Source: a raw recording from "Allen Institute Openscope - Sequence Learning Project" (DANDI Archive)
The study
Head-fixed mice on a running wheel passively watch three 2 s natural movie clips (A, B, C; greyscale footage of mice and their surroundings) while a multi-plane two-photon microscope images four visual cortical areas at two depths each. Random-order sessions come before and after training sessions, in which A-B-C repeats for 50 minutes, followed by 20 minutes of random order.

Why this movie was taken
It is one of many recordings and was not chosen for its content, so it may be uneventful. It is an excerpt of a training session (repeats 420-430 of 500, 42 min in; one earlier training session on record). Awake male mouse 680787, 101 days old, Cux2-CreERT2;Camk2a-tTA;Ai93(GCaMP6f); lateromedial visual cortex (LM), 155 µm deep. GCaMP6f in upper-layer excitatory neurons brightens when a cell fires. Left: fluorescence. Right: same field as dF/F against each pixel's median in this clip, 0% (black) to +23% (white); flickering speckle is noise. 142 frames, 0-59.26 s, about 0.42 s apart, each averaging 4 raw frames; smoothed, motion-corrected by the authors, no bleaching correction stated. Pixels 1.21 µm. Clips run back to back: A starts at 2.7 s, B at 4.7 s, C at 6.7 s, and so on. Recorded mean running speed is 0 cm/s throughout.

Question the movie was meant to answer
Do cortical neurons come to predict a learned sequence, and is any such prediction common to several areas?

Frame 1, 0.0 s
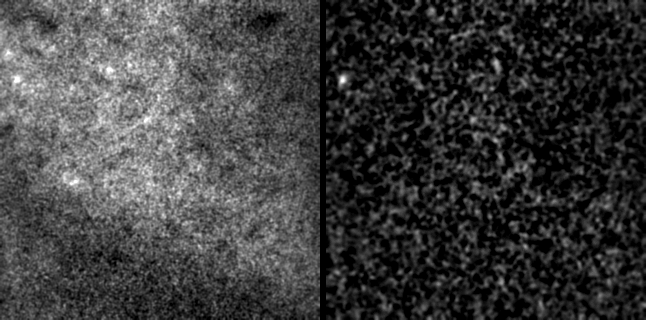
The tissue is layer 2/3 of the lateromedial area, a higher visual area that in mice receives strong input from primary visual cortex. Its excitatory neurons combine that feedforward drive with local recurrent and top-down input, while inhibitory cells, unlabelled here, typically keep their firing sparse. When a labelled neuron spikes, calcium enters through voltage-gated channels and binds GCaMP6f, which brightens within tens to hundreds of milliseconds. In other mouse visual cortex recordings the signal then halved in about 0.15 to 0.35 s, depending on how the sensor was delivered (PMC4177405), so at 0.42 s per frame a short burst may fill only one or two frames. After hundreds of A-B-C repeats, the experiment asks whether these cells merely follow each clip or fire in anticipation of the next.

At this moment the mouse is stationary and clip B is about 1.3 s in, with C due at 0.7 s. The population is mostly quiet: one compact source near the left edge stands clearly above its own median and matches a bright spot in the fluorescence, so a small soma or a dendrite is probably active. Elsewhere the dim neuropil and a few faint ring-like cell bodies, whose nuclei exclude the sensor, show only a slight shared brightening. The dark patches near the top are probably blood vessels; the dim lower region may be shadowed or weakly labelled. One frame cannot link the active source to clip B.

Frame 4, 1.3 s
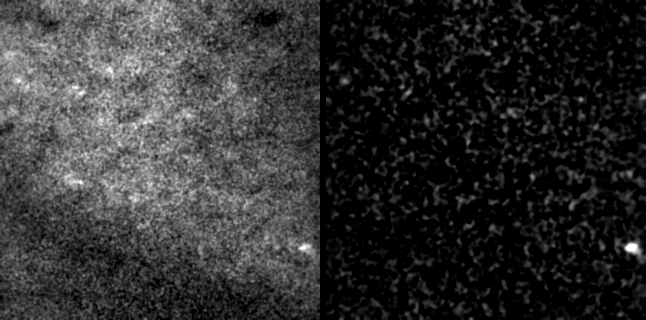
Different cells take brief turns firing across the change from clip B to C, as expected of sparse layer 2/3 coding. The source near the left edge peaks at 0.4 s, late in B, and is almost back to baseline by 0.8 s. By then two others are bright, one cut by the left edge and one in the upper right half, and both are gone by 1.3 s. Now, about 0.6 s into C, a strong, roughly soma-sized source appears near the right edge.

Each transient probably reflects a short spike burst, after which calcium is pumped out; loss within one or two frames is what GCaMP6f's decay predicts. Brain movement should disturb many structures together, so separately timed, isolated sources favour real firing. The 0.8 s pair falls too close to C's onset to separate late-B activity, anticipation and a response to C; only consistent recurrence in later cycles would tie any of these cells to a clip.

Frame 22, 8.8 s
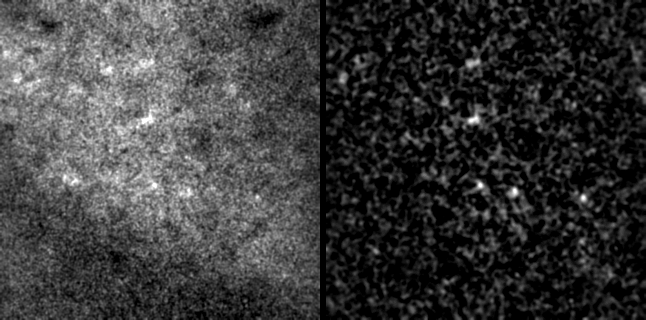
Firing stays sparse through one A-B-C cycle but comes in brief clusters. Two neighbouring sources near the top are bright at 2.5 s, late in C, and the lower one stays bright at 2.9 s, just after A begins, so its activity straddles the change. At 4.2 s, about 0.5 s before B, at least four sources brighten together in the lower part of the field, and nearly all are gone one frame later. Single cells follow in B and C, one near the centre brightening at both 5.5 and 7.6 s. Now, about 0.1 s into A, at least five soma-sized or smaller sources stand out.

The uppermost lies where the lower of the 2.5 s pair did, to within about 2 µm, so one cell has probably fired at two successive C-to-A changes; its former partner has not visibly joined it. This is the first hint of clip-locked activity, but two cycles could match by chance, and late-C drive, anticipation of A or a very early A response would look alike. The right-edge source, strong in C at 1.3 s, stays at baseline through this C. The slight field-wide rise now might be neuropil input or a brightness fluctuation.

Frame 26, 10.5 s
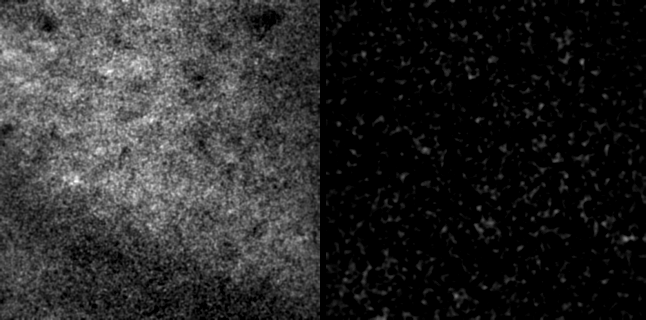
The population falls nearly silent through the rest of clip A, and the group seen at its onset is gone within one frame. By 9.2 s only one of those sources keeps a faint remnant, and the field-wide rise has also collapsed. GCaMP6f can fade this fast after a few spikes, so a brief synchronous burst is plausible. Sources and background rising and falling together could also come from a momentary shift in imaging depth, but the pattern of fixed bright spots and vessel outlines stays the same, which gives that little support.

What follows is modest: a few weak patches at 9.7 s and one small source in the lower right half at 10.1 s, probably a brief low-rate event, gone by 10.5 s. Now, about 0.2 s before B, only a faint spot near the right edge rises slightly above the speckle, so these cells show no visible build-up ahead of B in this cycle. Weak spiking may go undetected: even in zoomed-in recordings from this mouse line, only about 40% of single spikes were detected (PMC8060029).

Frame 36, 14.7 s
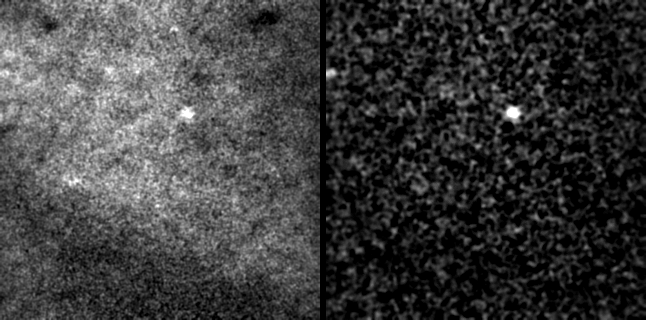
Single cells or small groups fire briefly in turn through B and C. A soma-sized source at the upper left edge is active at 11.8 s, about 1.1 s into B. At 12.2 s, 0.5 s before C, a cell right of centre brightens strongly, and the left-edge source that peaked late in B at 0.4 s brightens weakly at the same point in the clip. Only weak patches remain at 12.6 s. A much stronger source follows in the upper left third at 13.4 s, about 0.7 s into C, and is almost dark within 0.4 s, which GCaMP6f's decay allows after a short burst.

Now, right at the change to A, a different cell near the centre is bright, with a weaker source cut by the left edge. The image averages about 0.4 s, so late-C drive and anticipation cannot be separated, and a very early A response cannot be excluded. The multi-cell group of 8.8 s has not reappeared, and the upper-centre cell that fired around the last two C-to-A changes is silent, so neither marks this moment in every cycle. A slight field-wide rise does recur at this phase, possibly neuropil input or screen light leaking in.

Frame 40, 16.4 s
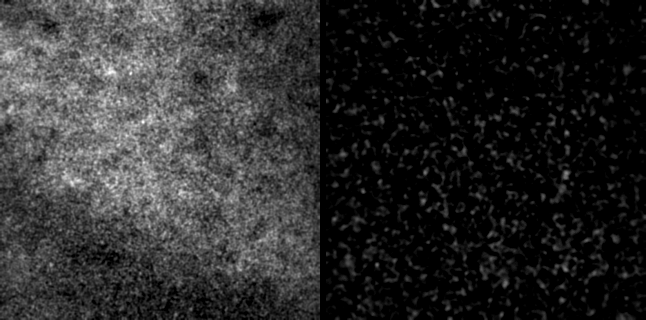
The central cell stays active into clip A and its calcium signal then decays, after which the visible population falls quiet before B. That cell is almost as bright at 15.1 s as at 14.7 s, faint at 15.6 s and indistinguishable from noise by 16.0 s. GCaMP6f should lose half or more of its signal in one of these frames, so the sustained brightness at 15.1 s suggests spiking continued past the clip change, and only the later fade is leftover calcium. A second, ragged source in the upper left third appears only at 15.1 s, about 0.4 s into A, perhaps a brief response to the clip.

Now, about 0.3 s before B, no cell stands out, so a second cycle shows no visible build-up ahead of B. The whole field also drops below its earlier level. Reduced neuropil activity could contribute, but a change in the imaging system or stray screen light could do the same, so the dimming alone is not evidence of neuronal suppression.

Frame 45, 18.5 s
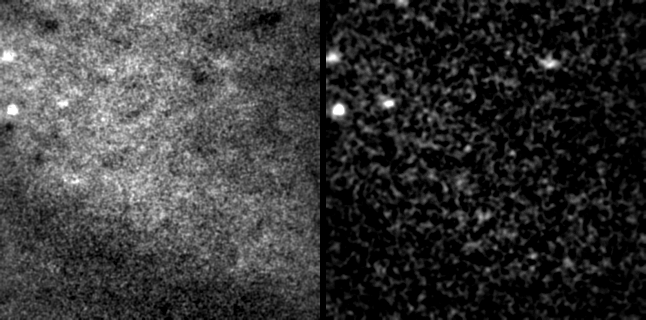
Four sources brighten together late in clip B, about 0.2 s before C, after a quiet stretch. One cell right of centre was briefly active at 16.8 s, just as B began, and another, weaker one in the lower left half at 17.2 s; nothing stood out at 17.7 or 18.1 s.

Two of the new sources lie at or near the left edge, one in the upper left and one in the upper right. The upper edge source lies where one fired during B at 11.8 s, one cycle earlier, and the upper-left one where faint patches appeared late in B at 0.4 and 12.6 s, so both cells may prefer clip B. The brightest edge source and the upper-right one have no counterpart in earlier B-to-C changes. Late-B drive or anticipation of C could explain the timing.

Such abrupt, simultaneous onset fits a shared burst. The field also rises slightly, but fixed structures look unchanged, so a shift in imaging depth is less likely. How these signals decay, and whether the same cells return, will help decide.

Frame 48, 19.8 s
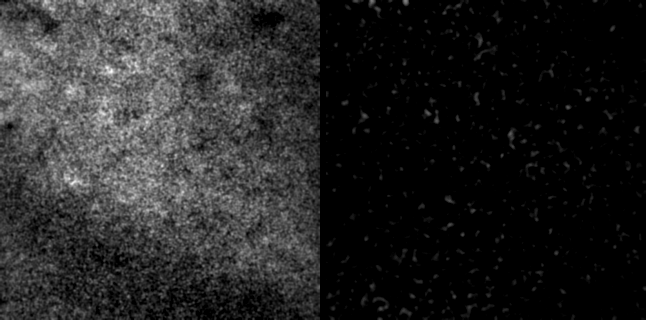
A few cells fire in the first half of clip C, and one of them has done so before. The group that lit up late in B is gone by 18.9 s, 0.2 s into C, including the very bright one near the left edge. GCaMP6f can clear that fast after short bursts, so the joint loss fits a brief shared event that ended with B.

A diffuse patch left of centre replaces them at 18.9 s, perhaps neuropil or an out-of-focus cell. At 19.3 s, 0.6 s into C, one compact source in the lower right half is strongly active, with another near the top edge and a weaker one near the right edge. That right-edge source occupies the place of the one that fired 0.6 s into C at 1.3 s, three cycles earlier, so a single cell has probably responded twice at this point in the clip while skipping the cycles between. Only a weak trace near the top edge remains now, and the whole field has dimmed. As at 16.4 s, that shared drop need not mean neuronal suppression.

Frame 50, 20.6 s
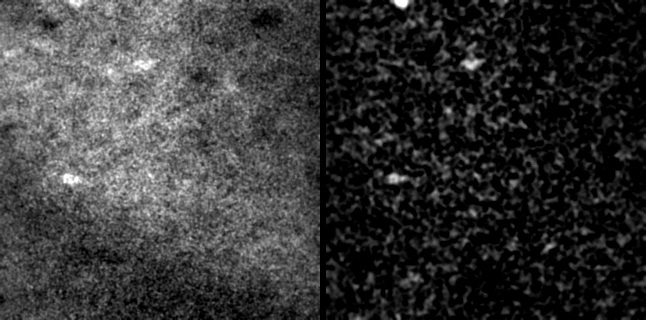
Three sources become active right at the change from C to A, after a quiet second half of clip C, and one is a cell seen at this change before. No cell stands out at 20.2 s, apart from faint signal at the top edge. By 20.6 s, the source cut by that edge is very bright, and two roughly soma-sized ones brighten in the upper centre and lower left. The upper-centre one lies where a source was bright at 2.5 to 2.9 s and at 8.8 s, so the same cell has probably fired at three of the four C-to-A changes so far. The lower-left one sits on a steadily visible labelled spot that also brightened just before and at the start of C at 6.3 to 6.7 s. The edge source is less certain, since motion can bring tissue in and out there.

The field-wide dimming reverses over the same 0.8 s. A shared rise has now accompanied three successive C-to-A changes, which hints at a clip-linked cause, either neuropil input or screen light. It also occurred late in B at 18.5 s, so it is not unique to this phase. Drive from late C, anticipation and a very early A response remain inseparable.

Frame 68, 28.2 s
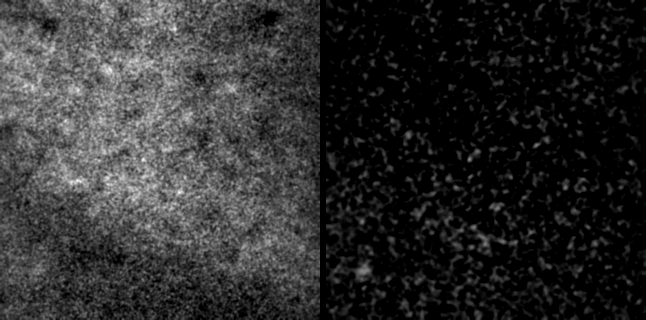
Different cells again fire in turn, and several return at clip changes. A quiet moment in mid-A (21.9 s) ends when an upper-right soma-sized source and a weaker one below and right of centre brighten at 22.7 s, 0.1 s before B; both persist at 23.1 s. The upper-right one also fired at 4.6 s and the other at 16.8 s, each around an A-to-B change. At 25.2 to 25.6 s an upper-centre cell is strongly active, 0.4 to 0.9 s into C.

Its neighbour, the cell that fired at 2.5, 8.8 and 20.6 s, becomes bright at 26.5 s, 0.3 s before A, and is still bright at 26.9 s. One cell has therefore probably fired at four of five C-to-A changes, here starting before A, which leaves late-C drive or anticipation and argues against a response to A. A central cell appears only at 26.9 s, just after A begins, and stays bright to 27.3 s, as an A response would.

The field-wide rise also recurs, now at four successive C-to-A changes. This favours a clip-linked cause such as neuropil input or screen light. Now, 0.6 s before B, a weak lower-left patch begins to appear where one of the 4.2 s group lay, also late in A.

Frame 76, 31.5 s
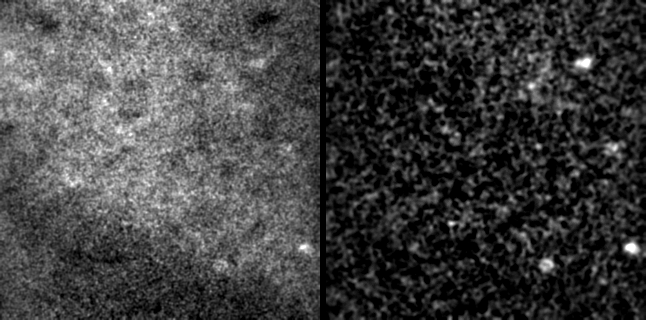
Cells fire in turn through clip B and into C, several at the point in the clip where they fired before. The weak lower-left patch strengthens at 28.6 s, 0.2 s before B, and is gone by 29.4 s, so one cell did brighten ahead of B. Late-A drive could explain it as well as anticipation.

At 30.3 s, 0.5 s before C, a cell right of centre fires strongly, its soma and what is probably a dendrite filling with signal; it fired at the same point in B at 12.2 s. A fainter signal persists to 31.1 s, consistent with calcium clearance. The left-edge source that was active late in B at 0.4 and 12.2 s brightens with it, as does one in the upper centre; the left-edge one is still visible at 30.7 s and gone by 31.1 s.

During C, a right-edge source and a ring-shaped lower-right soma strengthen from 31.1 to 31.5 s, when an upper-right source joins. The right-edge source lies exactly where one fired 0.6 s into C at 1.3 and 19.3 s, so a single cell is probably driven at this point in C, though not in every cycle. The lower-right soma also fired in the previous C, at 25.6 s. The field-wide rise now begins mid-C, so it is not confined to the C-to-A change.

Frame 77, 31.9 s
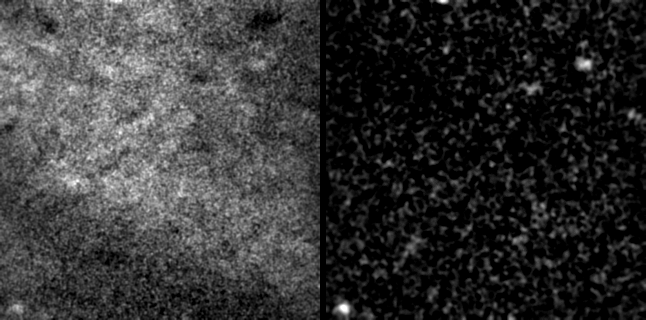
The active set turns over within clip C: one cell's calcium is probably decaying while others drop out and new ones appear. The upper-right source persists, dimmer but roughly soma-sized, now 1.2 s into C. That partial fade fits calcium clearance after a burst, perhaps with a few further spikes. A weak, irregular patch beside it also remains, probably a dim cell or neuropil.

The strong right-edge source and the ring-shaped lower-right soma, by contrast, are gone in one frame, just as the whole field dims. They had strengthened over two frames, which favours real firing, and fixed structures keep their pattern, so the loss probably marks the end of spiking followed by fast GCaMP6f clearance.

A compact cell in the lower-left corner is newly bright in the fluorescence too. It lies where a source was active at 1.7 to 2.1 s, 1.0 to 1.4 s into C, so this cell has probably fired twice in the second half of C, five cycles apart. A top-edge source also appears, though motion there could mimic firing. The mid-C field-wide rise has already collapsed, 0.9 s before A.

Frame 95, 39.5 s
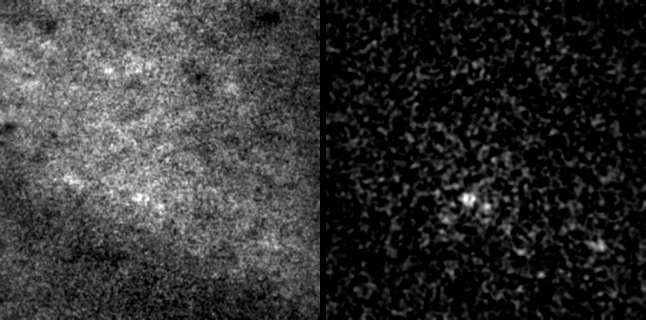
Activity passes rapidly from cell to cell through one full cycle, and many cells fire where in the sequence they had fired before. At 32.8 s, at the C-to-A change, the recurring upper-centre cell is intensely bright with its neighbour and a source near the top; only a trace is left at 33.2 s. At 33.6 s, 0.8 s into A, two strong sources appear below the centre with weaker ones to the right. At 34.5 s, 0.3 s before B, a compact lower-left cell is very bright while the field dims. It is in the same place as the patch at 28.2 to 28.6 s, so one cell has fired late in A in two successive cycles.

The cell right of centre then fires late in B at 36.1 s, a source cut by the left edge at the B-to-C change (36.6 to 37.0 s), and the right-edge cell strongly in C at 37.4 to 37.8 s. The upper-centre cell is bright again from 38.7 to 39.1 s, joined after A begins by the central cell of 26.9 s. Now, 0.7 s into A, two adjacent sources below the centre are active with a faint third. One was bright at this phase in the last cycle, which supports a response to A; late-A firing could still be clip drive or anticipation of B.

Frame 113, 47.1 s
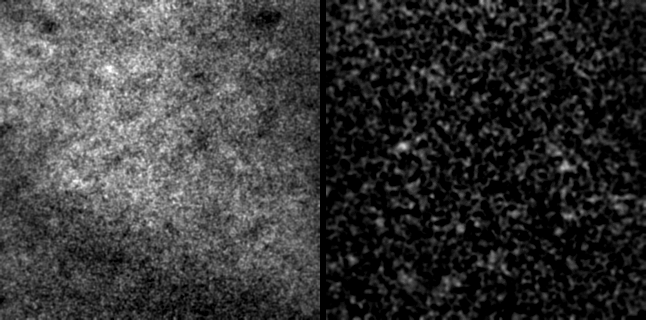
Strong bursts pass between a few cells, most at a point in the sequence where they have fired before. At 40.3 s, 0.4 s before B, the lower-left cell fires for a third successive cycle. At 40.8 s, as B begins, one upper-left cell fires intensely while its surroundings stay flat, with no earlier match; it is nearly dark by 41.2 s. At 42.4 s, late in B, a compact upper-left source returns where one was bright at 18.5 and 30.7 s.

At 43.3 s, 0.5 s into C, no cell stands out. The right-edge cell is absent at its usual phase, so its response to C is unreliable. An upper-right cell fires at 43.7 s, fades, and fires again at 44.6 s, 0.2 s before A, with an upper-left cell that also fired at this phase at 38.7 s. Both are still bright at 45.0 s, when two central cells join just after A begins: the one of 14.7 s and the one of 26.9 and 39.1 s. The upper-centre cell stays silent, as at 14.7 s. The lower-left cell skips this late A.

Several sources brighten at 46.7 s, just before B. Now, 0.3 s into B, only two weak sources appear. The slight field-wide rise now falls in B and was modest at the C-to-A change, so its link to that transition is loose.

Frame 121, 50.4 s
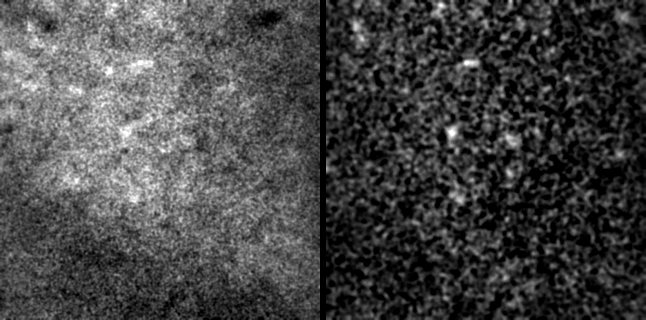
The population fires about one cell at a time through B and C, then many sources light up together late in C. A right-edge source is active at 47.5 s, 0.7 s into B. A faint, soma-sized one, higher along that side, appears at 48.8 s, just as C begins; each is silent in the next view. No cell stands out at 49.2 s, a lower-left source is bright at 49.6 s, and at 50.0 s the central cell of 14.7 and 45.0 s brightens.

Now, about 0.4 s before A, that cell has faded and at least five others are bright. They include a central source with a thin extension, probably a soma with a dendrite, and above it the upper-centre cell, looking elongated here, which has now fired at seven of nine C-to-A changes. The upper-left cell of 38.7 and 44.6 s is active too. This timing argues against a response to A and leaves late-C drive or anticipation.

The whole field also rises by its largest amount so far. Fixed structures keep their pattern, so a depth shift is less likely than neuropil input or another shared brightness change. The rise returning near C-to-A partly revives that link.

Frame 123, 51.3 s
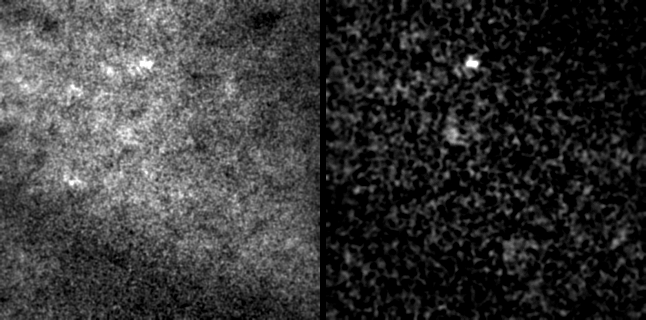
Two cells keep strengthening across the change from C to A, then diverge. By 50.9 s, 0.1 s into A, the central source and the upper-centre cell above it are far brighter while their surroundings dim, so spiking explains both better than the shared rise does. The central signal then fades to a faint, diffuse remnant, consistent with calcium clearance after a burst. The upper-centre cell stays bright 0.5 s into A, probably from continued firing. Both began before A, so late-C drive or anticipation could have started them, with A perhaps adding spikes.

Three other sources on the left flare at 50.9 s and are gone now. One is the upper-left cell that was already active at 50.4 s and had fired at this change at 26.9, 38.7 and 44.6 s, so it too tends to fire here; the other two appear only at 50.9 s and may be briefly driven at A's onset. The central source is not the one seen near this change at 14.7 s or at 26.9 s: all three lie tens of micrometres apart and are probably different cells. Of the three, only the 26.9 s cell, which brightens just after A begins, has recurred at three changes, and it is silent this time.

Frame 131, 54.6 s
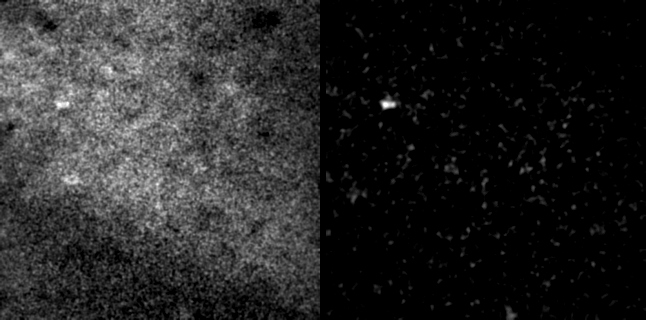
Firing passes quickly from cell to cell through late A and B, ending with one strong burst just before C. The upper-centre cell, still bright 0.5 s into A, is gone by 51.7 s, as GCaMP6f allows once spiking stops. A left-edge source and weaker ones below the centre replace it. At 52.1 s a source low in the field is strongly active, where others brightened late in A at 4.2 and 34.0 s.

At 52.1 to 52.5 s, up to 0.3 s before B, the lower-left cell is weakly active. It is in the same place as at 28.6, 34.5 and 40.3 s, so one cell has now fired late in A in four of the last five cycles. That regularity favours a clip-locked cause, but late-A drive and anticipation of B predict the same thing. Early B is quiet; at 53.4 s a soma-sized cell on the right fires as the whole field brightens, so that rise is again not confined to C-to-A.

A different, upper-right source is active at 53.8 to 54.2 s. Now, 0.2 s before C, a compact upper-left cell or dendrite is very bright while the field dims, favouring local spiking. It was also active late in B at 18.5, 30.7 and 42.4 s, so it too prefers this point without firing in every cycle. Late-B drive and anticipation of C remain inseparable.

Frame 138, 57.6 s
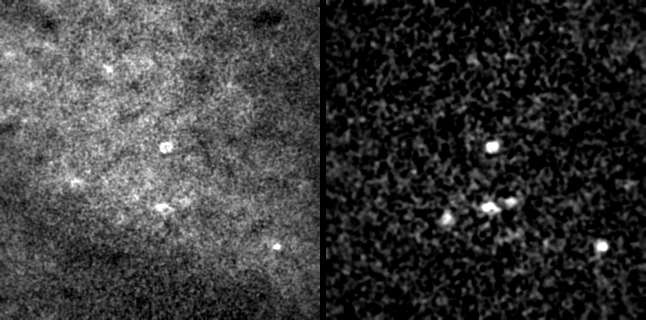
Cells tied to particular points in the clips fire again through C and into A. The compact upper-left source from late B vanishes as C begins. The right-edge cell then brightens faintly at 55.1 s, strongly at 55.5 s (0.7 s into C), and leaves only a remnant by 56.3 s. That rise and fade fits spiking and calcium clearance, and the place is the same as at 1.3, 19.3, 31.5 and 37.4 s, so one cell has fired at this point in five of ten presentations of C.

At 56.7 s, the change to A, the upper-centre cell fires for the eighth time in ten cycles, together with the lower-left source that paired with it at 20.6 s; both are gone 0.4 s into A. The early-A central cell is then weakly active at 57.2 s, as at 26.9, 39.1 and 45.0 s.

Now, 0.8 s into A, a ring-shaped central soma and four other sources are bright. Two below the centre and one in the lower right were also bright at 33.6 s, and more weakly at 39.5 s, at the same point in A, which supports an unreliable but real response to A. The whole field brightens slightly too, without a change in the pattern of fixed structures.

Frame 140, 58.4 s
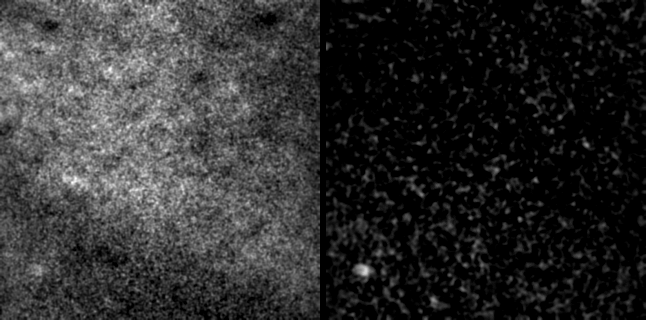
The group of cells active in mid-A falls silent, and a familiar cell fires shortly before B. By 58.0 s, 1.2 s into A, the ring-shaped central soma and the four other sources have all dropped to or near noise within one frame, leaving a weak right-edge patch where activity also occurred at this phase at 34.0 and 39.9 s. Brief bursts can clear that fast, and fixed structures are as sharp as before, so the joint loss more likely marks the end of a short response to A than a shift in depth.

Now, about 0.4 s before B, a roughly soma-sized source in the lower left stands out, faintly visible in the fluorescence too. It brightens as the rest of the field darkens, which favours local spiking. Its place is the same as at 4.2, 28.6, 34.5, 40.3 and 52.5 s, so one cell has fired late in A in six of the ten cycles; the corner source active during C at 31.9 s is a different cell. Late-A drive explains this regularity as well as anticipation of B, because in a fixed order the two always coincide.

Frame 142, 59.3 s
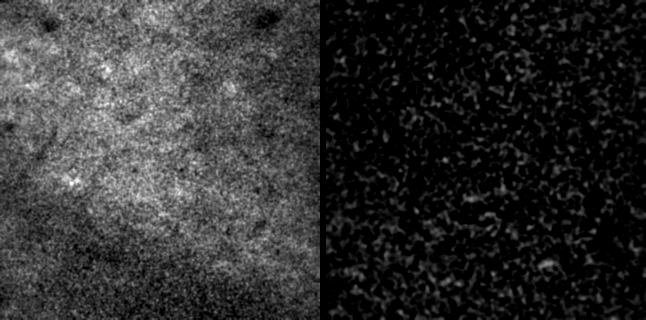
Firing passes from the lower-left cell to a different one at the A-to-B change, then the population falls quiet. By 58.8 s, as B begins, the lower-left cell retains at most a faint trace, and a compact source just below and right of centre becomes intensely bright in both views. Its surroundings stay near noise level, so a local burst in a small soma or dendrite is likely. It lies where sources brightened at the same change at 16.8, 22.7 to 23.1 and, weakly, 29.0 s, so one cell probably prefers this moment without firing in every cycle. Late-A drive, anticipation of B and a very early B response cannot be separated.

Now, 0.5 s into B, that source is gone, as GCaMP6f decay allows, leaving only weak patches.

Across these ten cycles, cells did recur at fixed points in the sequence: the upper-centre cell at eight C-to-A changes, the lower-left cell late in six presentations of A, the right-edge cell in five of C. Such sparse, time-locked episodes that vary in strength also describe V1 responses to repeated movie clips (PMC8397750). They show that the clips, or the learned order, pace these cells; a fixed order cannot tell which, and one area cannot test whether prediction is shared.

